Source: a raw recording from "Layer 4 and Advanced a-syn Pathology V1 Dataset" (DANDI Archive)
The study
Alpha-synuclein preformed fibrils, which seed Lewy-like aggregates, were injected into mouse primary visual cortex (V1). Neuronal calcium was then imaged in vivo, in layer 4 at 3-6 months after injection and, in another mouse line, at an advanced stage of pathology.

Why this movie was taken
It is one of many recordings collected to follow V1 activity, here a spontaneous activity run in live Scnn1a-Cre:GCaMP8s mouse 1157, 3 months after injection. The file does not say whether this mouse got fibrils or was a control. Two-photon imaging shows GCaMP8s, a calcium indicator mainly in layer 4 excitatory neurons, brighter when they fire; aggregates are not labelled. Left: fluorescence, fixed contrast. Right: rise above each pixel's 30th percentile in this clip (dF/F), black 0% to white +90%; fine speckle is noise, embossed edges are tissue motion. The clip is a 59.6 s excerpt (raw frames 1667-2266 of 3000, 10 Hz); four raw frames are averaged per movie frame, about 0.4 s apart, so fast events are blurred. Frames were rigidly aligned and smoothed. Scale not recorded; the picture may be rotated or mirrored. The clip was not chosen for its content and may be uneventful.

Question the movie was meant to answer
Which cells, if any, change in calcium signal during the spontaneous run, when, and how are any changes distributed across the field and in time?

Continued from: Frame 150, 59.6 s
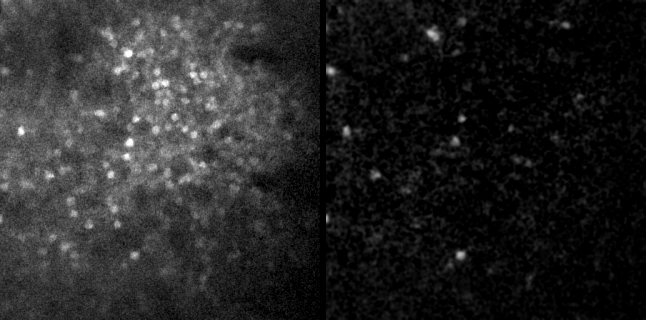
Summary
Layer 4 excitatory neurons in V1 combine thalamic and recurrent input, and inhibition generally limits their firing. GCaMP8s brightens as spikes admit calcium and dims as calcium clears.

Throughout the clip, a few scattered neurons were strongly active while most stayed near baseline. Early activity passed between cells (0–14 s), with the side-border soma climbing by 9.6 s. From 15.6 s a scattered group gathered. In one 0.4 s step at 17.2 s the distant soma, one inside the patch, the far-edge cell and one below the upper vessel shadow rose together, joining the active member of a close pair; an upper-border soma and a cell beyond the far edge followed by 18.8–20 s. Most stayed raised until about 26 s, probably through repeated spiking, then wound down over 2–4 s. Other neurons took over, notably the one near the lower vessel shadow, active from 28 to 38.4 s with dips. During probable movement around 39–41 s its close neighbour fired, and the close-pair cell fired again. Activity was minimal at 42.4–43.6 s, restarted at 47–49 s, weakened, rose in another small set at 54–55 s and ended with scattered firing, partly in cells used before.

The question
The movie answers this partly. Individual neurons clearly change at different times: the distant soma and the close-pair member at 22.4 s, the soma near the lower vessel shadow at 38.0 s, and a different scattered set at 59.6 s. Active cells lie inside and outside the dense patch, without an obvious spreading wave. Timing is mostly staggered, but the 17–26 s episode is shared by about seven separated cells. It involves a small subset, not a population-wide burst.

Spike rates, exact onsets and weak events remain unresolved because of averaging, clipping and noise. The diffuse signal rises and falls abruptly, by about 17% in the patch and 13–15% even in the vessel shadows, so movement, focus or out-of-focus light contributes. Treatment is unknown and aggregates are unlabelled, so no alpha-synuclein effect can be judged.

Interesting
1. Some neurons may be recruited together repeatedly. The distant soma, one inside the patch and the one below the upper vessel shadow are raised at 0.0 s and at 17–26 s, and the last reappears briefly with other group members at 40.4 s. They could share input or belong to a recurrent ensemble. The first and last occasions include movement, so a returning focal plane is possible. Seven group traces correlate strongly (mean r about 0.8), but they were picked after the fact and one episode dominates. Confidence is low to moderate; test whether co-activation across all 3,000 frames exceeds that in time-shifted traces.

2. A few neurons hold plateaus for many seconds, then decline together (from about 26.4 s). Sustained drive, perhaps linked to behavioural state, could explain this. Very few other somata dim during the plateau, as a focus shift should cause, so I am moderately confident of prolonged firing, but not of its cause. Unclipped traces, electrophysiology and running or pupil records would test it.

3. Diffuse signal often changes within 0.4 s without matching somatic firing. A spontaneous run from another mouse showed no jumps of this size. It could report axonal or dendritic input seen partly out of focus, but movement or focus shifts are at least as likely. A calcium-insensitive second fluorophore and axial tracking would separate them.

